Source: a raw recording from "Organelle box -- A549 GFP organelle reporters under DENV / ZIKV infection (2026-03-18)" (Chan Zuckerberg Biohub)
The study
Live human A549 lung adenocarcinoma cells, each well carrying one GFP-tagged organelle marker, were imaged in 3D every 6 h on a spinning-disk confocal, with Dengue virus, with Zika virus or uninfected (two wells). For RAB11A there are 9 Dengue fields, 9 Zika fields and 18 uninfected fields.

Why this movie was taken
It is one field of the Zika well, D6, in a systematic collection comparing organelle reporters across conditions; it was not chosen for what it shows. Left: GFP-RAB11A (recycling endosomes), a maximum projection that may not span the whole cell depth, reduced in size, gamma 0.7, fixed contrast; the brightest parts can saturate. Right: label-free phase, one plane, reconstructed from brightfield. Scale 0.353 µm per pixel. There are only 4 frames, at 0, 6, 12 and 18 h after the first frame; filming began a few hours after virus was added, dose not given. No channel reports which cells are infected. Cells can move, divide or detach unseen between frames. Bleaching, drift and focus are not corrected. Fields of one well may overlap and are not independent replicates.

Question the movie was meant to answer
Do the RAB11A signal and the cells' number or shape change over 18 h in a Zika-exposed well, and if so how, compared with uninfected and Dengue wells?

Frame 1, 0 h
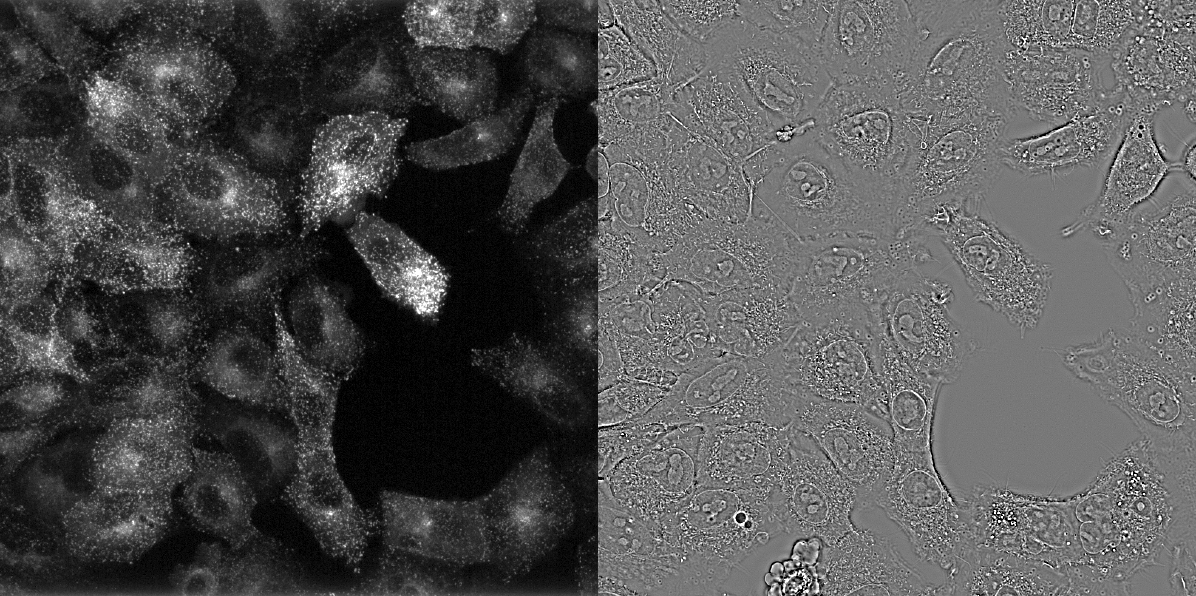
These A549 cells constantly take up plasma membrane and return much of it to the surface through recycling endosomes. RAB11A, a small GTPase, marks those carriers: when GTP-bound, it recruits effectors that link them to microtubule and actin motors and to the tethering machinery. In many cells, the carriers gather near the centrosome and fan out from there. Zika virus replicates on ER membranes and leaves through the secretory pathway. Work on related flaviviruses has implicated RAB11 in virus release, so infection might redistribute this compartment, or cell stress might do so indirectly.

Here the recycling system looks intact: GFP-RAB11A forms scattered puncta around dark nuclei, with a compact juxtanuclear focus in several cells. Signal differs widely between neighbours, probably reflecting reporter expression as well as cell thickness, so brightness cannot identify infected cells. One cell extending into the open gap concentrates RAB11A on the gap-facing side of its nucleus, as if its recycling traffic were polarised, though one frame cannot show whether that end leads its migration.

Most cells are spread and attached, with clear nuclei and nucleoli. One blebbed, rounded cluster near the lower edge is probably dying, but its cause is unknown. Widespread cytopathic damage is not evident; this is an early post-exposure baseline, not an uninfected one.

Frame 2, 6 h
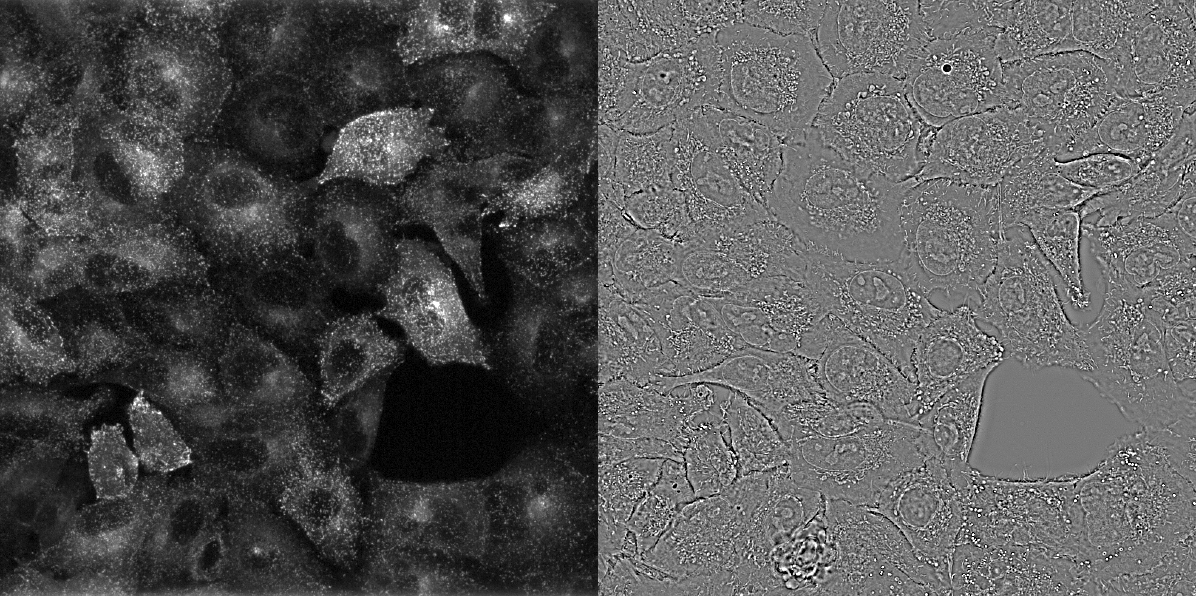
The A549 sheet is closing its gap: cells around the margin have spread and crept inward, shrinking the largest bare area by about two thirds. This takes adhesion, actin-driven protrusion and membrane and integrin turnover, so the population still behaves as motile epithelium with no obvious loss of cells.

The cell with gap-facing RAB11A has probably advanced in that direction, its nucleus by roughly 15 µm, if it is the broad, bright cell now bordering the remaining space. It covers about a third more area with almost the same total reporter, so it looks dimmer because it has flattened, not because it has lost RAB11A. Its brightest puncta now lie beside the nucleus; the polarity may have relaxed as it spread against neighbours. The bright cell above it also keeps its total signal but has exchanged a dense focus for more even puncta; spreading, focus, preparation for division or infection could each contribute.

Two small, bright cells at lower left are probably daughters of an unseen division: together they carry about the reporter that one larger cell carried there before, split nearly evenly. The blebbed cluster persists without obvious dying neighbours. RAB11A remains punctate, and typical brightness across the cells is unchanged, so no common Zika-linked redistribution is evident.

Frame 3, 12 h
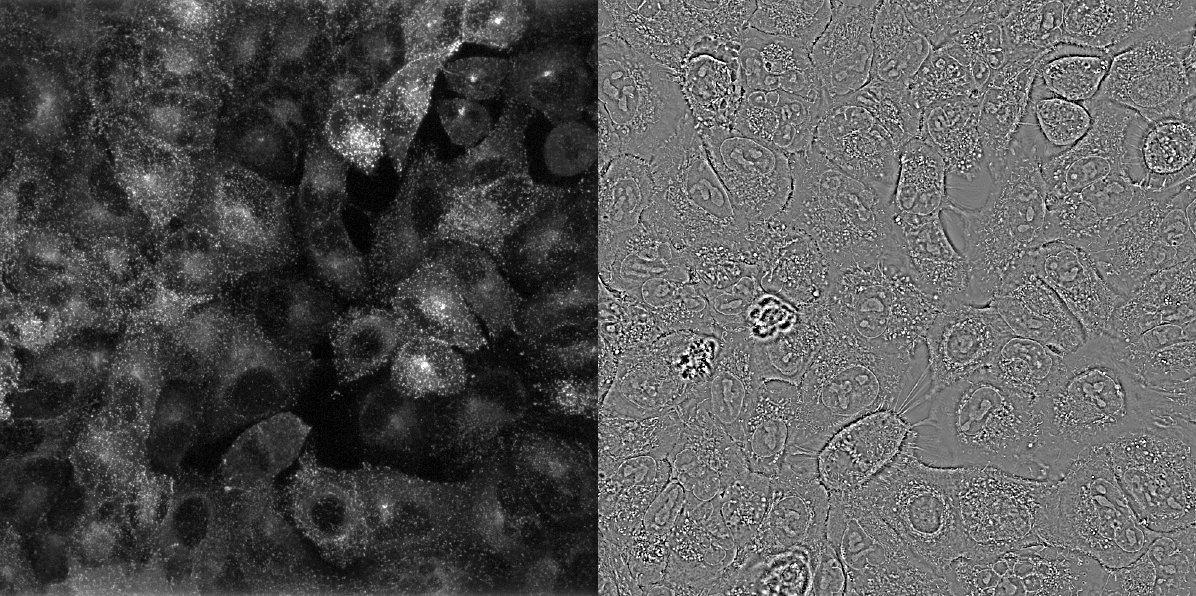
The sheet is still healing and proliferating, which argues against widespread Zika cytopathic damage so far. Broad, thin, RAB11A-dim cells now cover most of the former pocket, though small spaces have opened higher up, so cells are rearranging rather than simply filling in.

Both of the brightest cells have probably divided. Where the bright gap-edge cell stood there are now two neighbours, each with its own nucleus and juxtanuclear focus, and where the bright cell above it stood there is a second such pair. In each place the two cells together carry roughly the single cell's earlier reporter, shared nearly equally or a little unevenly, as expected if cytokinesis partitions the recycling compartment and each daughter rebuilds a centrosome-associated hub; six hours still leaves the lineage inferred. Two dimmer compact cells near the upper right, each with a RAB11A focus, are probably also recent daughters. A round cell at the right and a contracted oval one at the lower centre, both with retraction fibres and diffuse RAB11A, are probably mitotic. Recycling endosomes reorganise through division in other cells, so local RAB11A changes need not mean infection.

Two additional blebbed bodies left of centre suggest sporadic death, or drifting debris. Elsewhere RAB11A stays punctate and perinuclear, with no shared shift.

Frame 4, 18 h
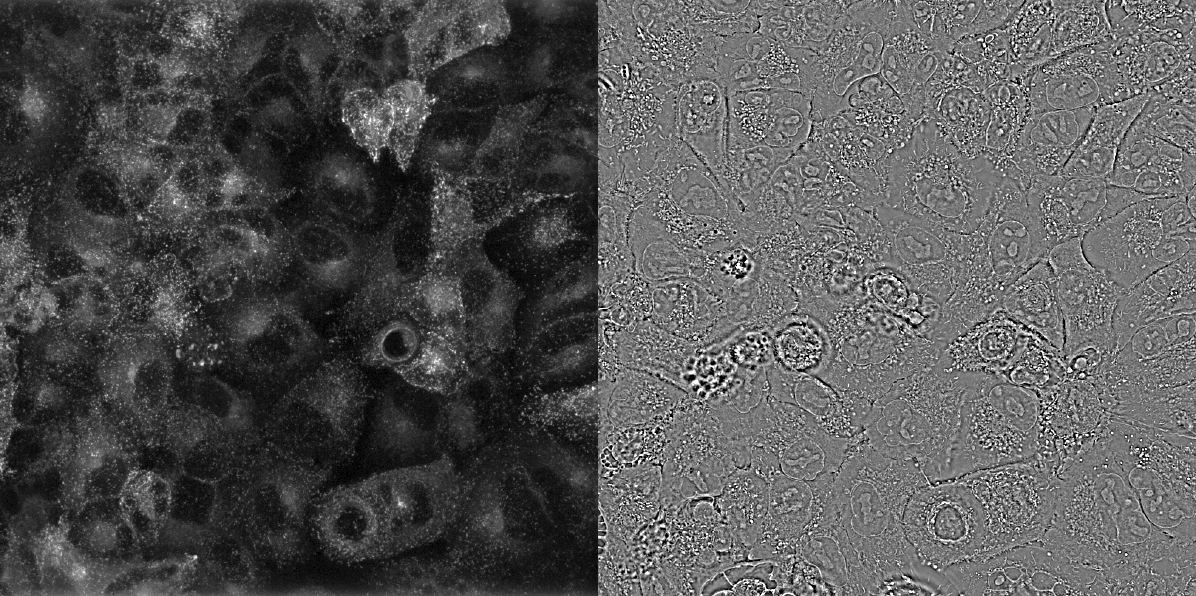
The A549 sheet is still spreading and has nearly sealed its spaces, but death is becoming more visible: five or more blebbed or granular bodies now lie left of centre, where two lay at 12 h, and others have appeared along the lower edge. One rounded body carries coarse RAB11A clumps, probably endosomes collapsing in a dying cell. Some bodies may be drifted fragments. Similar rounded or granular bodies also increase in two other fields of this Zika well and are scarcer in the two uninfected fields examined, so virus injury is a reasonable suspicion, but these cells are not shown to be infected.

The two presumed mitotic cells are no longer rounded, consistent with completed division, though their daughters cannot be traced. Several bright cells have lost compact RAB11A foci: the bright upper pair now carries signal across tapered bodies and along edges, and the upper gap-edge cell shows a diffuse dome, while the lower one keeps its focus. Recycling carriers may have dispersed from the centrosome as cells changed shape, but a focus shift could mimic this.

Beside the lower gap-edge cell, RAB11A tightly rings a dark round space about 8 µm across. Phase shows a nucleus-like body there inside contracted, granular cytoplasm, and a cell with a larger, loosely ringed nucleus stood nearby at 12 h. It is probably that cell shrinking, perhaps dying; an engulfed cell remains possible. Most other cells remain punctate, with no field-wide shift in RAB11A.

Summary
A549 cells keep returning internalised membrane and adhesion receptors to their surface through RAB11A recycling endosomes, and the layout of these carriers varies with cell shape, migration and division. At 0 h the carriers were scattered puncta, often with a juxtanuclear focus, and one cell held most of its signal toward the open gap. By 6 h the sheet had closed about two thirds of that gap and this cell had probably advanced and flattened without losing total RAB11A. By 12 h thin cells covered the former pocket. The two brightest cells had each probably divided, because a pair in each place shared about the single cell's reporter; a pair at lower left had probably arisen the same way by 6 h. Two rounded cells with retraction fibres and diffuse RAB11A were probably mitotic. By 18 h the sheet was nearly continuous, the rounded cells were gone or had respread, and several bright cells had more dispersed carriers. Blebbed or granular bodies, few at first, were more numerous left of centre and along the lower edge. Most cells stayed attached, with intact nuclei and punctate RAB11A.

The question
The movie answers this partly. Cells spread and divided, so the field became more crowded; nuclei were not counted exactly. Typical RAB11A brightness over the cells changed by less than a tenth in 18 h. Only the brightest puncta faded, and puncta stood out slightly less with time in every field compared: this one, two more from the Zika well, two uninfected and one Dengue. Crowding, flattening, bleaching or focus therefore explain this better than Zika does. Gaps shrank in all six fields. The difference was in rounded, blebbed or granular bodies: at 18 h regions of strong, coarse phase contrast covered about 4-5% of the three Zika fields, about 1% or less of the two uninfected fields and 2% of the Dengue field. That measure includes some mitotic cells, and only one Zika well was sampled. In other work, A549 cells given Zika MR766 at one infectious unit per cell began to round at about 24 h after infection [PMC9431523], so 18 h of filming, begun a few hours after exposure, may catch only the onset. Infection is unmarked and the first frame is already post-exposure. The field suggests early cell death in the Zika well but shows no RAB11A change specific to Zika.

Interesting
1. At 18 h RAB11A closely rings a small round space beside the lower gap-edge cell, probably the nucleus of a shrinking neighbour. A nearby ringed space is the nucleus of a cell already visible at 6 and 12 h, which now shares one smooth outline with its neighbour; overlap, partial wrapping or fusion could do this. In entosis the outer nucleus is typically crescent-shaped and the inner cell sits in a large vacuole [PMC10907354], neither of which is clear here. Confidence is moderate for the nuclei, low for engulfment. DNA, membrane and LAMP1 staining in z-stacks would separate these possibilities.

2. The gap-facing RAB11A at 0 h preceded probable movement that way. Recycling may supply integrins to the front. Confidence is low, from one cell. Imaging every few minutes with a centrosome marker, then acutely inhibiting RAB11A, would test it.

3. Dying bodies cluster by 18 h, one with coarse RAB11A clumps. Local viral spread, a clonal weakness or drifting debris could do this. Confidence is moderate for clustering and for an excess over the uninfected fields examined, low for cause. A live infection reporter with a caspase dye, mapped across several wells per condition, would help.

